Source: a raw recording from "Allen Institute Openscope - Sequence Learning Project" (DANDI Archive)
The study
Head-fixed mice on a wheel passively watch three 2 s greyscale natural clips (A, B, C) while two-photon imaging covers four visual cortical areas at two depths each. Random-order sessions come before and after training on repeated A-B-C. It asks whether neurons come to predict a learned sequence, and whether this is common to several areas.

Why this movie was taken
One of many recordings, not chosen for its content; a random-order session, 28 min in, with 2 training sessions on record. Awake female 677038, 106 days, Cux2-CreERT2;Camk2a-tTA;Ai93(TITL-GCaMP6f); area PM, 191 µm deep. GCaMP6f in upper-layer excitatory neurons brightens with firing. Left: fluorescence, fixed contrast. Right: dF/F against each pixel's clip median, black 0%, white +28%; flickering speckle is noise. 142 frames, 0-59.26 s, about 0.42 s apart, 4 raw frames averaged each, so brief events are blunted; smoothed, motion-corrected, 1.21 µm/pixel. Onsets (s), back to back: A -1.2, 10.8, 20.8, 24.8, 38.8, 58.8; B 0.8, 12.8, 28.8, 36.8, 40.8, 42.8, 46.8, 56.8; C 4.8, 6.8, 8.8, 14.8, 22.8, 26.8, 30.8, 34.8, 44.8, 48.8, 50.8, 52.8; grey 2.8, 16.8, 18.8, 32.8, 54.8. Running speed: 0 throughout.

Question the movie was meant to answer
Does fluorescence in this field change over the minute, where and when, and does any change relate to clip or grey-screen onsets?

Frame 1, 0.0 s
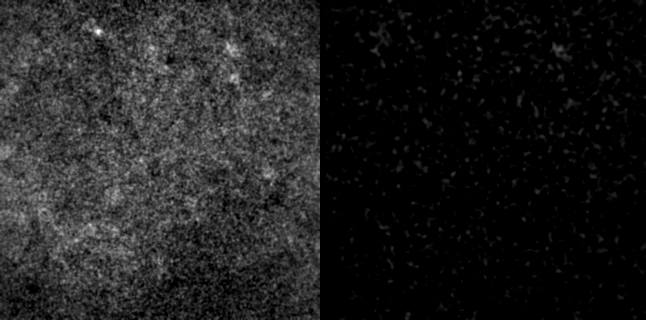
The tissue is layer 2/3 of area PM, a higher visual area that receives input from primary visual cortex. Its Cux2-lineage excitatory neurons carry GCaMP6f: spikes open voltage-gated calcium channels, calcium binds the sensor, and the cell brightens within tens to hundreds of milliseconds, then fades over several hundred more. Fluorescence therefore follows recent firing, and 0.42 s averaging blurs single spikes. From other work, upper-layer cortical neurons fire sparsely, and locomotion often raises visual gain; this mouse sits still throughout. With clips in random order, the movie can show whether cells respond to an image or its onset, but one minute cannot by itself show learned prediction.

At 0.0 s clip A has been on for 1.2 s, and the population is close to its baseline. A few compact bright spots, probably somata or processes with high resting calcium or sensor level, stand out from dim neuropil, the mesh of axons and dendrites. Most of them show no matching rise in dF/F, so bright does not mean active here. One cell in the anterior-or-posterior unknown upper part of the field coincides with a faint dF/F patch, perhaps weak or decaying activity, but it barely exceeds the speckle. No coordinated response to A is evident.

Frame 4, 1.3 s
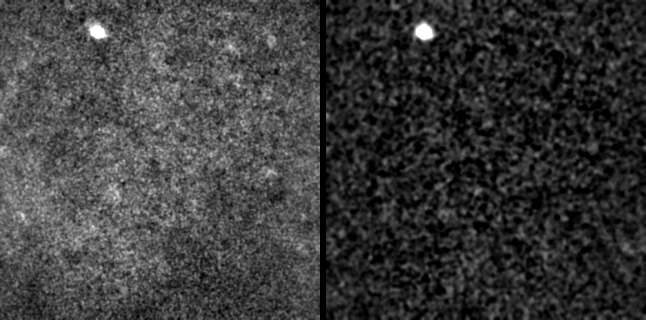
One neuron fires strongly while the rest of the population stays near baseline. The cell that was a small bright spot at 0.0 s, with no clear dF/F signal, brightens sharply by 0.4 s and spreads to a soma-sized, saturated patch by 0.8 s. It is still saturated at 1.3 s, so it probably fired a burst, with calcium entering faster than it was cleared. The rise starts late in clip A, before B begins at 0.8 s, so B's onset cannot have triggered it. A late feature of A or spontaneous firing could have.

At 0.8 s faint oblique streaks line up away from this soma and are gone by 1.3 s. The tissue stays in register to within a fraction of a micrometre, so these are more likely its dendrites, or processes active with it, filling with calcium than a lateral shift.

At 1.3 s dF/F lifts weakly and evenly across the whole field, about 0.5 s after B's onset. Shared neuropil input is possible, but stray light from the screen could do the same, so this is not yet a response to B.

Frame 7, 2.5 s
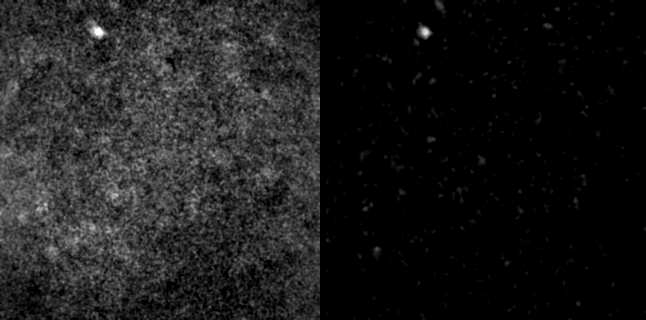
The strongly firing neuron is now recovering: its burst has probably ended or slowed, so pumps and buffers clear calcium faster than new spikes bring it in. Its dF/F patch is smaller at 1.7 s, loses its saturated edge by 2.1 s and is clearly dimmer at 2.5 s, though still well above its surroundings. In other preparations GCaMP6f fades over several hundred milliseconds after a few spikes; because saturation hides the peak, this slower fade could mean a large calcium load or a few late spikes. B continues throughout without rekindling it.

The field-wide lift fades slightly through 2.1 s, then falls abruptly almost everywhere by 2.5 s, before grey begins at 2.8 s. Neuropil activity may have dropped, but such a uniform change could also come from axial movement or screen light leaking into the detector. No second neuron clearly fires; a faint patch over a dim spot at 2.5 s needs confirmation.

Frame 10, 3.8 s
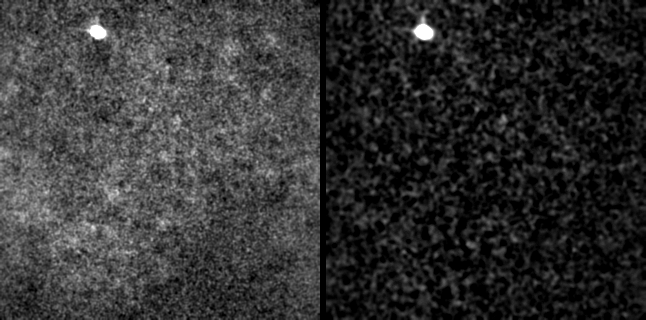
The same neuron starts firing again, and its recovery gives way to a second calcium rise that builds over about a second. Its signal is lowest at 2.5 s, then climbs through 2.9 and 3.4 s to a larger, fully saturated soma by 3.8 s, so spiking probably resumed weakly and then intensified. Short extensions from the soma at 3.8 s may be proximal dendrites filling with calcium. Grey replaced B at 2.8 s, but much of the brightening at 2.9 s is shared with the surrounding tissue, and the cell's own rise comes mostly later. That gradual build fits a simple offset response poorly; with an earlier burst late in A, spontaneous bursting is at least as plausible.

The field-wide dip at 2.5 s has reversed by 2.9 s, as the screen turns grey. The further lift at 3.8 s is no larger than ordinary frame-to-frame scatter, so it neither supports a neuropil response nor counts against screen light. The faint patch at 2.5 s did not persist, and two tiny spots at 2.9 s vanish by 3.4 s, so no second active cell is established.

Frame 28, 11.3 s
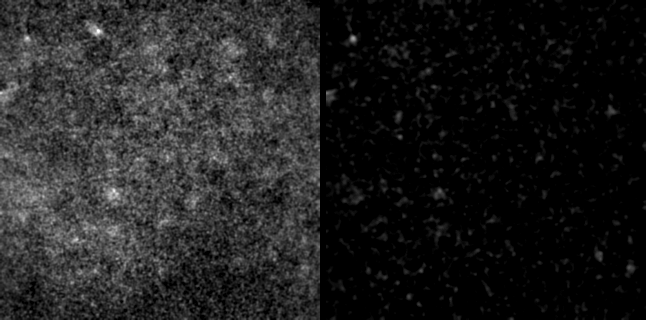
Activity is no longer confined to one neuron, and two cells now fire together in each of three successive C clips. A cell near the side border is raised at 5.5 s, 0.7 s into the first C, and a mid-field cell saturates by 5.9 s; both fade by 6.7 s. Both return at 7.6 s, 0.8 s into the second C, and again at 9.7 s, 0.9 s into the third, with quiet between. That repeated phase fits a response to what C shows rather than to its onset, though three presentations are few.

Other firing has no such tie. The first neuron stays saturated from 3.8 to about 8 s, across grey and two Cs, probably through repeated spiking, and is near baseline by 11.3 s. A corner neuron saturates by 4.2 s, during grey and before C, so C's onset did not start it; it fades by 5.9 s. The first neuron's close neighbour fires at 9.7 and 10.1 s, and a lower mid-field cell bursts at 10.5 s, late in C.

The field-wide signal is high in the first half of each C and low late in it, so it follows clip phase; neuropil and screen light remain unresolved.

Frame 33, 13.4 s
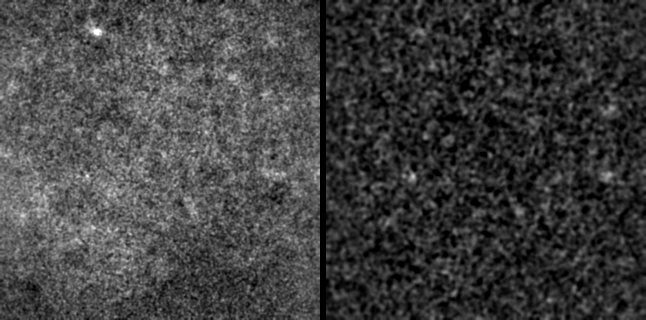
Small groups of neurons keep taking short turns through the second half of clip A. One cell in the lower part of the field is active at 11.8 and 12.2 s, from about 1 s into A, and gone by 12.6 s; another, on the opposite side of the field, appears at 12.2 s and persists to 12.6 s. Two successive frames each make brief firing more likely than noise. The first neuron, which stays bright even at rest, then rises again at 12.6 s, peaks at 13.0 s and dims by 13.4 s. Its rise began before B's onset at 12.8 s, late in A as its first burst did. None of this is a shared A response.

A tiny saturated point appears at 13.0 s only. A short burst in a small process could clear within a frame, but a process drifting through focus is a good alternative.

The field-wide lift returns at 13.0 s and strengthens at 13.4 s, after a dark stretch through most of A. It also followed the first B and the Cs, so onset-related neuropil input is plausible. However, the lift is even, reaching dim regions too, and screen light still fits.

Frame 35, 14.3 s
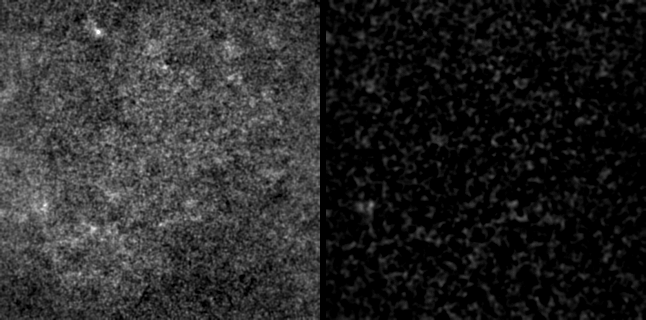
The field-wide signal collapses again before clip B ends, while only one small structure plausibly fires. The lift eases at 13.9 s and drops almost everywhere by 14.3 s, about 1.5 s into B. The first B gave much the same sequence: an early lift, a slight fade, then a steep fall by 1.7 s. The earlier Cs also ended low, so the change follows the clips rather than B alone. Neuropil driven by clip content could do this, but so uniform a fall within about 0.4 s also suits screen light following the clip's brightness; axial motion becomes less likely without being excluded.

Against this, a compact spot in the lower middle of the field, faint at 13.4 s, brightens at 13.9 s and nearly vanishes by 14.3 s, probably a brief calcium rise in a small soma or process. The spots raised near the field's edges at 13.4 s do not persist. A resting-bright structure on the opposite side rises at 14.3 s, but one frame cannot separate firing from a tissue shift.

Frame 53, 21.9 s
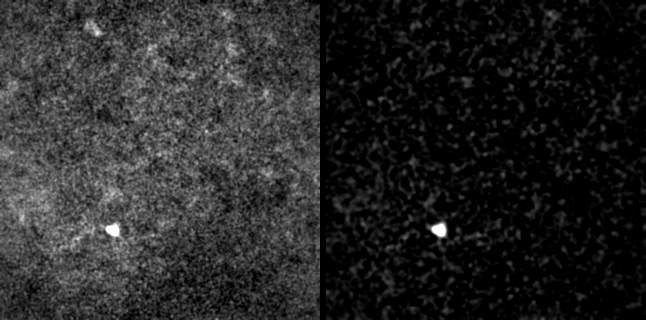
The pair of cells that fired in the three earlier Cs fires together again in this one, strengthening their tie to C. The cell near the side border is quiet at 14.7 s, raised by 15.1 s and strongest at 15.6 s, 0.8 s into C, when its mid-field partner also rises. The first neuron saturates at 15.1 s, and a spot at the upper border joins at 15.6 s. All were quiet just before C, so these rises fall within it. The mid-field cell fades by 16.4 s; the side-border cell fades too, then rises briefly again at 16.8 s, as grey begins.

Grey brings only scattered events: brief weak spots at 17.7 and 18.9 s, a soma near the upper corner at 20.2 s, and at 20.6 s one saturated soma with a weaker spot, both before A begins. Spontaneous activity is likely. At 21.9 s, 1.1 s into A, the lower cell that fired about 1 s into the previous A is saturated, probably after a burst. Two As at the same phase suggest it responds to A's content.

The field-wide signal holds an intermediate level through grey, varying little, and is lower in A; that fits clip-locked light or neuropil.

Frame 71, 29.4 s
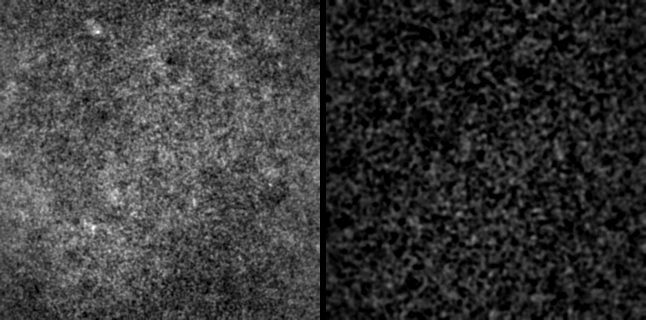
Some neurons now repeat a clip's response weakly or out of place, while others fire in short turns. The lower cell that fired about 1 s into two As is quiet by 22.7 s, rises faintly 0.8 to 1.3 s into the A at 24.8 s, and then saturates at 27.7 and 28.2 s, in C. Its preference for A is therefore not exclusive. The C pair is no more reliable: the side-border cell rises weakly at 23.5 s, 0.7 s into C, its partner does not, and both miss the C at 26.8 s.

The first neuron bursts again by 22.7 s, just before C begins, and fades to near baseline by 26 s. A thin oblique process beside it lights up at burst onset, in the place of the streak seen in its first burst, so it is probably a dendrite of this cell. A border cell bursts at 25.6 s, two cells rise together at 26.5 s, and two others fire briefly at 27.3 s, 0.5 s into C. All are quiet at 29.4 s.

The field-wide signal is again high early in each clip and low late in it, strengthening clip-locking without separating neuropil from screen light.

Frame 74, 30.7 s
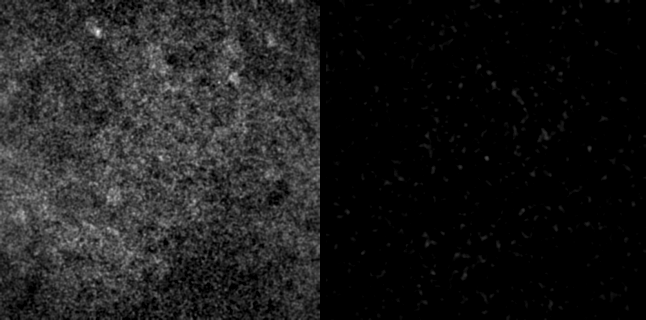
One neuron fires briefly about 1 s into clip B, then recovers as the field-wide signal falls again. Its soma goes from baseline at 29.4 s to saturated at 29.8 s, shrinks and dims in place by 30.3 s, and is lost by 30.7 s. That course fits a short burst followed by rapid calcium clearance, unlike the first neuron's long plateau. The field-wide drop may also hide a small residue. A faint extension from the soma at 29.8 s may be a dendrite filling with calcium.

Two weaker compact spots rise only at 29.8 s. Brief coactivity is possible, but one frame each is thin evidence. A late feature of B could have driven these cells, but no matching group response was noted in the two earlier Bs.

The field-wide lift holds at 29.8 s, eases at 30.3 s and collapses by 30.7 s, before C begins. This third rise and late fall strengthens the link to B's time course, while neuropil and screen light both remain possible.

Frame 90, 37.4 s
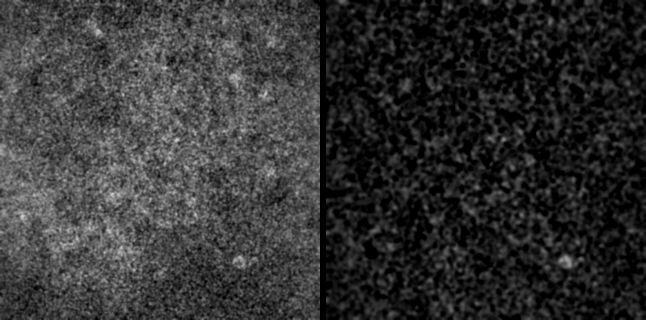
After several quiet seconds one neuron bursts late in clip C, and another fires early in the B that follows. The first, in the upper part of the field, is at baseline at 36.1 s, saturated at 36.6 s, 1.8 s into C, and already fading at 37.0 s. It was gaining calcium before the switch, so B did not trigger it. A small spot at 35.7 s lasts one frame.

The second neuron lies near the lower border. It is still at baseline at 37.0 s, 0.2 s into B, and raised at 37.4 s, with a brighter rim around a dimmer centre, as expected when the nucleus excludes GCaMP6f. Its rise therefore falls within B. A faint soma-sized patch during grey at 34.0 s does not persist, and the C pair stays silent through both Cs, so that response skips clips.

The field-wide signal is low late in the first C, intermediate in grey, higher 0.5 s into the next C, low by 36.1 s, then high again early in B. The lift is therefore not specific to B. Dependence on clip phase fits screen light or shared neuropil input.

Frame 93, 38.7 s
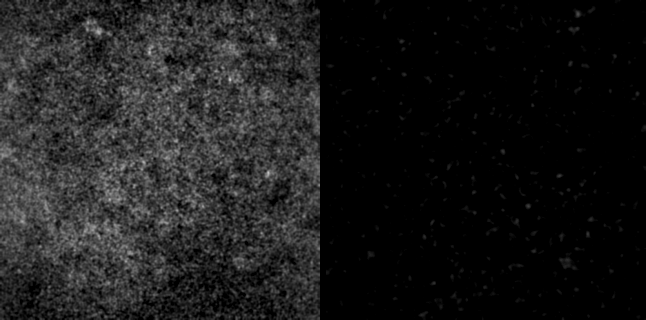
The neuron near the lower border is now recovering: its spiking has probably stopped or slowed, and calcium is being cleared. Its ringed soma at 37.4 s shrinks and dims at 37.8 and 38.2 s, leaving only a trace at 38.7 s. The fade runs through the rest of clip B without rekindling. The last step probably exaggerates the recovery, because signal falls across the whole field at the same time.

That field-wide signal holds at 37.8 s, eases by 38.2 s and collapses by 38.7 s, just before A begins at 38.8 s. This fourth B follows the earlier time course, with the steep fall again about 1.4 to 1.9 s in. It strengthens the link to clip phase, but the even drop still fits screen light as well as shared neuropil input.

At 38.2 s a soma-sized spot near the lower corner and a smaller one near the same side border rise, then vanish. Brief firing is possible, especially in the corner cell, but one frame each cannot establish it.

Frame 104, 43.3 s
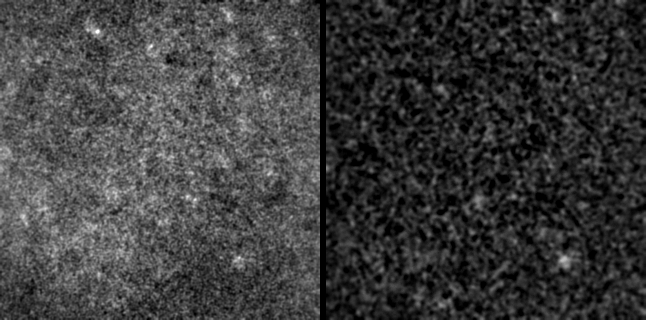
The lower-border neuron that fired early in the B at 36.8 s is active early in another B: its soma is unapparent from 39.5 to 42.9 s and clearly raised by 43.3 s, 0.5 s into the clip. It was still at baseline just after the onset, so spiking began within B, at about the same phase as before. It shows no clear rise at 41.2 or 41.6 s in the intervening B, so its link to B is suggestive but unreliable. Spots in mid-field and at the upper border also rise at 43.3 s, and still need confirmation.

During A, the lower cell that fired about 1 s into earlier As rises again, weakly, at 39.9 s, 1.1 s into the clip. That recurrence supports a response to A's content, with strength varying from trial to trial. A mid-field soma shows a faint ring around a darker centre at 39.5 s only, perhaps brief, weak firing.

The field-wide signal falls to a low level within A, lifts by 41.2 s, is higher at 41.6 s, falls by 42.4 s and returns at 43.3 s. Two successive Bs restart the same course, strengthening clip-locking without separating neuropil from screen light.

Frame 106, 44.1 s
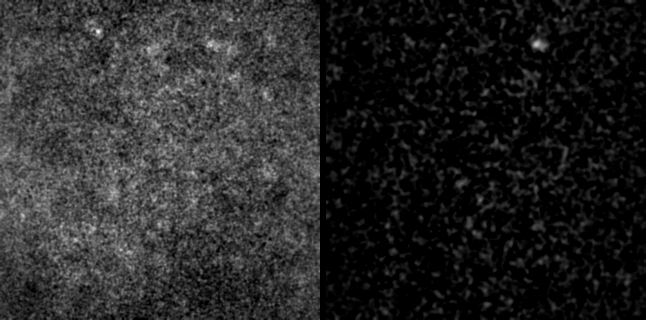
Three neurons or processes now overlap within clip B, but rise and recover at different times. A soma near the upper border, unremarkable at 43.3 s, saturates by 43.7 s, 0.9 s into B, then dims and softens in place by 44.1 s. A short burst followed by calcium clearance fits this course, and the rise falls wholly within B. The same cell rose more weakly at 29.8 s, 1.0 s into another B, beside the stronger burst of a different neuron. A late feature of B could drive such firing, but it was quiet in the other Bs, so two of seven may be chance.

The faint mid-field spot from 43.3 s brightens into a compact point at 43.7 s and is nearly gone by 44.1 s, making brief firing more likely; the upper-border spot then is not the bursting soma and is not confirmed. The lower-border neuron only fades, so its firing has probably stopped.

The field-wide signal eases slightly, then collapses by 44.1 s, repeating B's time course.

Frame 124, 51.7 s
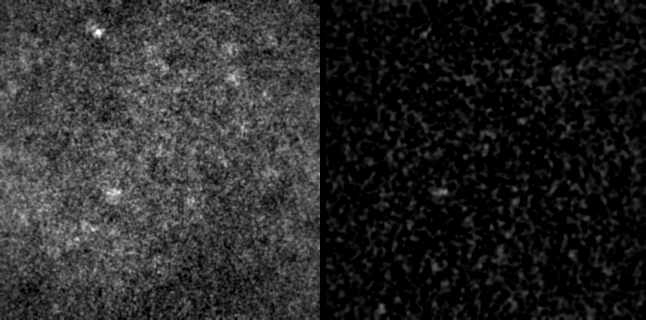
Neurons again take separate turns, and the first neuron gives the strongest burst. It shows no clear rise at 48.8 s, late in B, but is saturated by 49.2 s, 0.4 s into C, then fades through 50.4 s to near baseline by 51.7 s. The oblique process that lit up with its bursts at 0.8 and 22.7 s does so again at 49.2 s only, so it is probably this cell's dendrite despite the gap between them. Its bursts have started late in A, within grey and early in C, so no single clip drives it.

The side-border cell of the C pair rises at 49.6 s, 0.8 s into C, its usual phase, without its partner; neither clearly responds to the C at 44.8 s. Early in that C an elongated structure beside the soma that burst at 43.7 s is active at 45.4 s, with two weaker spots; all are quiet by 46.7 s. At 47.1 s, 0.3 s into B, three separated cells rise together and fade within a frame or two. A lower mid-field cell rises faintly at 51.7 s.

The field-wide signal is high early in each clip, low at 50.4 s late in C, and intermediate at 51.7 s, still following clip phase.

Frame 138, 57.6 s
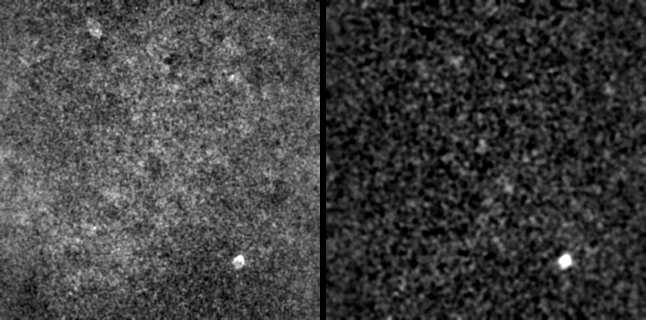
The C pair fires together once more, and then the lower-border neuron bursts in B. The side-border cell rises at 53.4 s and its mid-field partner joins at 53.8 s, 1.0 s into C; both are gone by 54.6 s. Both missed several intervening Cs, so the response is probabilistic, but its clip and phase have stayed consistent.

After grey, the lower-border neuron that fired early in the Bs at 36.8 and 42.8 s shows nothing distinct at 56.7 s, is raised at 57.2 s, 0.4 s into B, and is saturated at 57.6 s. Three Bs with a rise 0.3 to 0.6 s after onset, and no such rise in A, C or grey, favour a response to early B, although it skipped the other Bs. A different neuron near the upper border fired later in B, so B may recruit several cells at different moments, each on only some trials.

The lower mid-field cell raised at 51.7 s has faded by 52.5 s. The field-wide signal is intermediate mid-C, low late in both Cs, intermediate in grey and highest in B. Phase-locking is strengthened, its source still unresolved.

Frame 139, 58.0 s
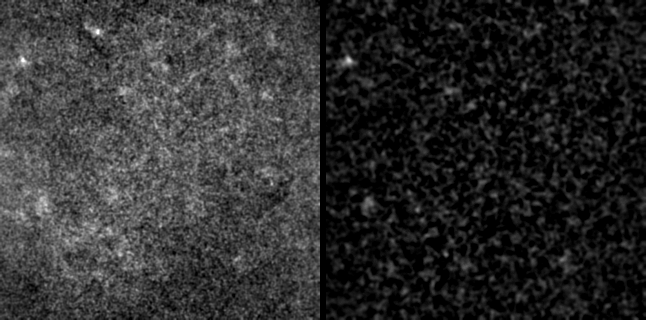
The lower-border neuron's burst is over: its soma, saturated at 57.6 s, keeps only about a fifth of that rise at 58.0 s, still within B. Calcium is being cleared once spiking stops, and other short bursts in this field have lost as much within 0.4 s, so no change of focus is needed to explain it. The first neuron, near the upper border, keeps its resting brightness, which also argues against a focus shift.

A small cell or process near one side border brightens at the same moment, and a soma-sized patch further down that side rises weakly. Neither was evident at 57.6 s, so firing in the second half of B is possible. The second lies where a resting-bright structure rose late in the B at 12.8 s, but a single frame leaves both unconfirmed.

The field-wide signal falls steeply about 1.2 s into B, close to the 1.3 s drop at 44.1 s. This again fits clip phase, with screen light and neuropil unresolved.

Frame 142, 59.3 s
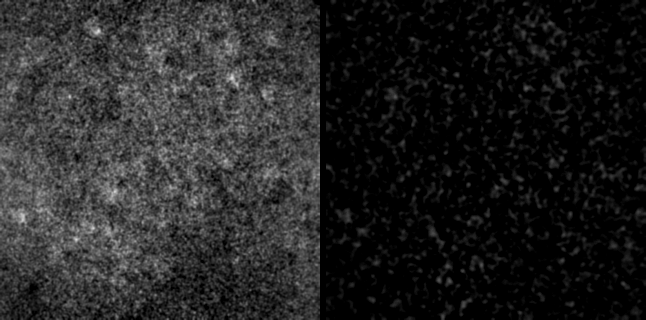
Single neurons or processes keep taking turns through the end of B, and then the population falls quiet as A starts. The small border spot active at 58.0 s is gone by 58.4 s, when a mid-field structure saturates with short extensions, perhaps a soma and its proximal dendrites. It too is gone by 58.8 s, as after other brief bursts here, though one frame cannot exclude movement through focus. A small point persists at 58.4 s where the soma-sized patch was, making brief firing there more likely.

At 58.8 s a different compact cell brightens right at the switch to A. Averaging leaves its start uncertain, and only a trace remains by 59.3 s, so A's image did not clearly drive it. The lower cell that fired about 1 s into earlier As cannot be judged, because the view ends 0.5 s into this one.

The field-wide signal stays low through late B and early A, again following clip phase. Over the minute, activity is sparse and variable; no cell answers every presentation, but a few fire repeatedly at one phase of one clip.

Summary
In layer 2/3 of area PM, spikes let calcium into Cux2-lineage excitatory neurons and GCaMP6f brightens; pumps and buffers then clear the calcium and the signal fades. Single spikes are often missed with this sensor line (PMC8060029), so the events seen are probably mostly bursts. Over the minute, sparse activity passed between cells while the mouse sat still. The first neuron, bright even at rest, burst at 0.4–2.5 s and again from about 3 s, staying saturated from 3.8 to about 8 s across grey and two C clips. It burst again at 12.6–13.0, 15.1, 22.7 and 49.2 s. A few other cells returned at one phase of one clip: a pair in C, a lower cell in A, a lower-border cell in B. Other cells fired once or twice, including a corner neuron in grey (4.2 s) and bursts at 10.5, 20.6, 25.6, 27.3, 29.8, 36.6, 43.7 and 47.1 s. A weak, even field-wide signal rose early and fell late in the clips and stayed intermediate in grey. By 59.3 s only traces of activity remained.

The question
Yes, fluorescence changes, and part of the change relates to the clips. Among cells, one near the side border rises about 0.7–1.0 s into 7 of 12 C clips (5.5, 7.6, 9.7, 15.6, 23.5, 49.6, 53.8 s) and in no A or B; once it rose as grey followed C. A mid-field cell joins it in five of these and fires clearly at no other time. A lower cell rises about 1 s into four of five As (11.8, 21.9, 25.6, 39.9 s) but also once in C (27.7 s). The lower-border cell rises 0.3–0.6 s into 3 of 8 Bs (37.4, 43.3, 57.2 s) only. These follow clip content more than onset, and they skip presentations. Most other firing, including the first neuron's, shows no tie, and grey evokes no consistent response. The field-wide signal also follows the clips, high early in B and C and low late in all three, but is probably not neuronal. Learned prediction cannot be judged here.

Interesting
1. The field-wide rise and fall is probably screen light. It adds nearly the same amount to dim and bright tissue, although their fluorescence differs almost twofold, whereas neuropil activity should scale with the indicator. The same clip-by-clip course appears in PM recordings from other sessions and another mouse, and more weakly in V1. Changes within grey are no larger than scatter. Clip-locking is sure; the source is likely. Replaying the clips with the laser off would settle it.

2. Cells selective for one clip and phase, yet absent on many trials, fit other work in which V1 neurons answer natural movies in brief, precisely timed but stochastic episodes (PMC8397750). The C pair's tie is unlikely to be chance; the A cell is fairly convincing, the B cell weaker, since many cells were examined. All trials of the session, with pupil size as a state measure, would test this and show whether the pair's misses coincide.

3. The first neuron's seconds-long plateau contrasts with the brief bursts elsewhere. Sustained spiking is probable; slow clearance or an unhealthy cell is less so, because its later bursts fade sooner. A thin oblique process lights up at the start of three of its bursts (0.8, 22.7, 49.2 s), probably its dendrite invaded by spikes. Full-rate unsaturated traces and a volume stack would test both.

